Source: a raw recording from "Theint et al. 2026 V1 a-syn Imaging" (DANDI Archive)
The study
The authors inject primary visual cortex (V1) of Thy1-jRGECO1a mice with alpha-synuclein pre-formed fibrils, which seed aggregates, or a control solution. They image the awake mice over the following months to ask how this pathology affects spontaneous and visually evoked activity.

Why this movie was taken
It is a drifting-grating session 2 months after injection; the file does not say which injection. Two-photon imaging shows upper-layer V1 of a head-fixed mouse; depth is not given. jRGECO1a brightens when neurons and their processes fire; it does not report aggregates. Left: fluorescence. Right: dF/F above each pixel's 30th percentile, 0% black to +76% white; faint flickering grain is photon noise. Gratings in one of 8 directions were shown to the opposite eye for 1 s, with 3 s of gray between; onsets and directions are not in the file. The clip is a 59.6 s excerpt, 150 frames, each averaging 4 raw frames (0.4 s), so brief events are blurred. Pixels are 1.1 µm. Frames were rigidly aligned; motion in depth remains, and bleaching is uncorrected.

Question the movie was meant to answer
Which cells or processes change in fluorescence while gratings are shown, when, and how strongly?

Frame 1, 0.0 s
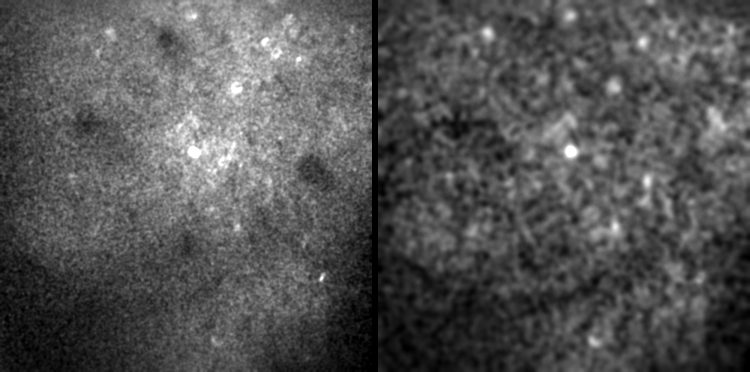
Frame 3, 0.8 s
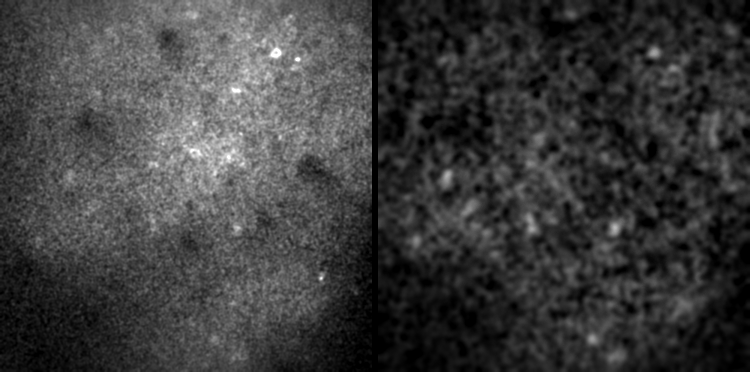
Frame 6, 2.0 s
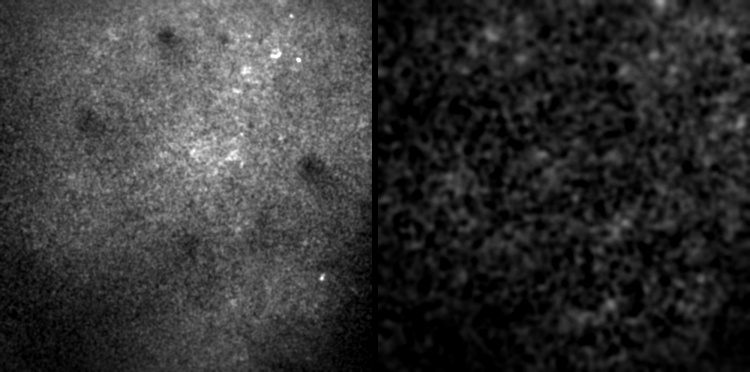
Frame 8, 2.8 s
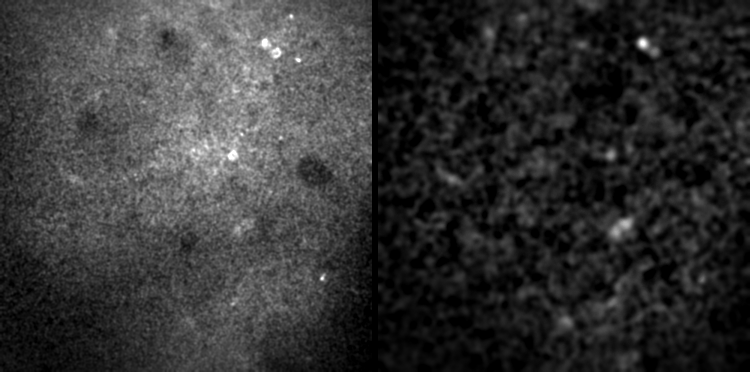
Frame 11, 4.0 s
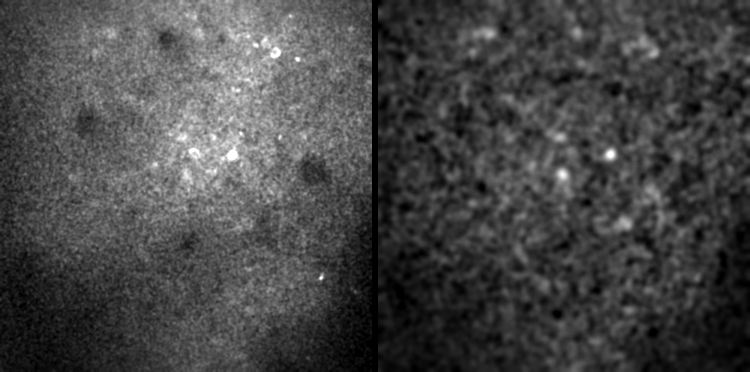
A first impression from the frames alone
The response pattern may repeat every eight cycles, as if eight directions were shown in a fixed order. The notes count 16 neuropil rises about 4 s apart. Pairing each rise with the one eight later (32 s) gives similar amplitudes from the second rise on: 16/13, 13/11, 13/12, 18/14, 8/3, 11/13 and 7/5%. My rough correlation from these rounded values is about 0.85 without the first pair (22/7%) and only about 0.4 with it. The two weakest early rises (20.0 and 27.6 s) pair with the two weakest late ones (51.6 and 59.6 s), although 59.6 s is the last frame and may be cut short. The cell pattern repeats too. At 11.6 and 44.0 s, eight cycles apart, the same set is bright: the cluster neuron, the short streak left of centre, the third central body, the patch above the right-hand vessel, the body below it and the upper-left body, with neuropil favouring the upper half. The 15.2 and 48.0 s rises both recruit cells in the lower half. With eight directions, a fixed order would repeat at exactly this lag, so directions might be recovered up to an offset although the file omits them. The background does not give the order, and I found the match after looking, so chance is possible. The 8.0/39.6 s pair does not match well in cells.

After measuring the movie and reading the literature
Responses repeat every eight gratings: likely fixed order
In one mouse watching striped patterns, and less strongly in a second, the set of visual-cortex cells that lights up tends to come back every eighth pattern (32 s), as expected if eight movement directions were shown in the same repeating order, which the released files do not state.

What could not be tested comes first: no stimulus log was available, the source paper could not be opened, and a 59.6 s clip holds under two rounds of eight gratings. The recurrence is measured; its cause is inferred.

Cells in primary visual cortex prefer particular grating directions. If eight directions came every 4 s in an unchanging order, each cell's preferred stimulus, and so the active set of cells, would return every 32 s. The first reader suspected this from matching frames.

In the main movie it holds up. The field brightens every 4.00 s. Comparing which bodies respond in each cycle, the three most alike of 105 cycle pairs are all eight apart, and six of seven testable pairs match; the first does not. The recurrence is absent from the gray gaps, absent at wrong cycle lengths, and present at all six ROI counts tried. Lag 8 scores 0.41 and every other lag 0.06 or less. All six bodies named at 11.6 and 44.0 s are bright both times. Still, only 16 of 100 ROIs repeat individually beyond chance; the evidence is in the population.

Replication is uneven. Mouse 649 shows lag 8 (0.23, p = 0.0002), significant at five of six ROI counts. Mouse 904 is weaker (0.16, p = 0.003) and passes at only two of six. My first analysis missed both. The black-screen movies are not significant in a check, but each crosses 0.05 at some ROI count, so the test is lenient and mouse 904 is suggestive only.

Other parts of the original argument fail or weaken. The neuropil amplitude match depends on dropping the first rise, and the neuropil map does not repeat. The field biases are much smaller the second time.

A fixed order is the best explanation for the main movie (about 0.93). Chance, reshuffled blocks and motion each predict something not seen; a slow brain rhythm is unlikely, though same-mouse spontaneous movies show small bumps near 32 s. Averaging, alignment and contrast have no 32 s period and could not have made it. In the main movie alone the pattern also fits regular 45-degree steps; this is one of three movies and post hoc.

Fixed-order gratings are ordinary: PMC8397766 presented 12 directions in order. What is left is practical: these unlabelled sessions might be sorted by stimulus up to an offset, and a fixed order confounds tuning with the preceding direction. Injection status is unknown, so nothing here bears on synuclein.

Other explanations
1. Chance match after looking. Main: p = 0.0002 phase-corrected, and p = 0.010 even if the lag had been free to choose. The shuffle test is lenient (spontaneous p down to 0.014), but no control is as strong or as stable as main. About 3% for main, about 30% for mouse 904.

2. Order randomised anew in each block. Predicts no consistent lag-8 excess over neighbouring lags; main has 0.41 against 0.06 or less. About 2% for main.

3. Slow rhythm of brain state near 32 s. Predicts recurrence outside stimulus windows; these are null in main. Against me: spontaneous movies of the same mouse show small bumps at 32-33 s. Subtracting the population mean proved no real test, because correlation already removes it. About 3%.

4. Motion in depth, bleaching or display processing. Would act on the whole field or slowly; the neuropil map does not repeat and isolated bodies do. About 1%. Rigid alignment, 4-frame averaging, the left-panel contrast and a fixed per-pixel baseline have no 32 s period, and I measured the left panel. Excerpting cannot create the repeat, but limits it to under two rounds.

5. One random order drawn once and reused. Same prediction; a form of the best explanation, not separated from a 45-degree series.

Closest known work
PMC8397766 (opened), the nearest: two-photon imaging of awake mouse V1, 8 repeats of 12 drifting gratings 'presented in order' in 30-degree steps, 2 s on, 4 s gray. Same: fixed-order gratings with gray gaps, stable grating responses. Differs: order stated rather than inferred, 12 directions, GCaMP6s, no synuclein.

PMC6181368 (opened, passages): Thy1-jRGECO1a mice, 8 drifting directions, tuned V1 cells. The passages read do not give the order.

PMC8643497 (opened, passages): synuclein pathology and cortical two-photon imaging; no grating passage found.

PMC11015011 (not opened, abstract): model-free ensembles in V1 during visual stimulation; not stimulus-order recovery.

Left as new: only the inference that this dataset's unlabelled sessions probably used a fixed order. The biology is established.

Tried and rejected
- First 20-30 ROI analysis: no lag-8 effect in mouse 649 (-0.03, 0.10) or 904 (-0.17, -0.16). Linear detrending, noise-scaled ROI choice and more ROIs were adopted after seeing this, so the replication is not blind.
- 30 s high-pass: rejected; a spontaneous movie reached p = 0.006 with it.
- ROI-count sweep: main 6 of 6, mouse 649 5 of 6, mouse 904 2 of 6; spontaneous 1, 1 and 3 of 6 counts at p < 0.05, and 8, 2 and 3 of 100 ROIs individually. This lowered my confidence in mouse 904.
- Mouse 904 with 30 ROIs: block p = 0.42 (phase 6) and 0.24 (phase 7). A fake 4.4 s cycle gives 0.11 against 0.16 for the true one. Its 32 s autocorrelation peak does not exceed other 4 s multiples.
- Population-mean removal: dropped as evidence, it is nearly a null operation for correlations.
- Neuropil amplitude and map: rejected as evidence.
- Shared order across mice: inconclusive.

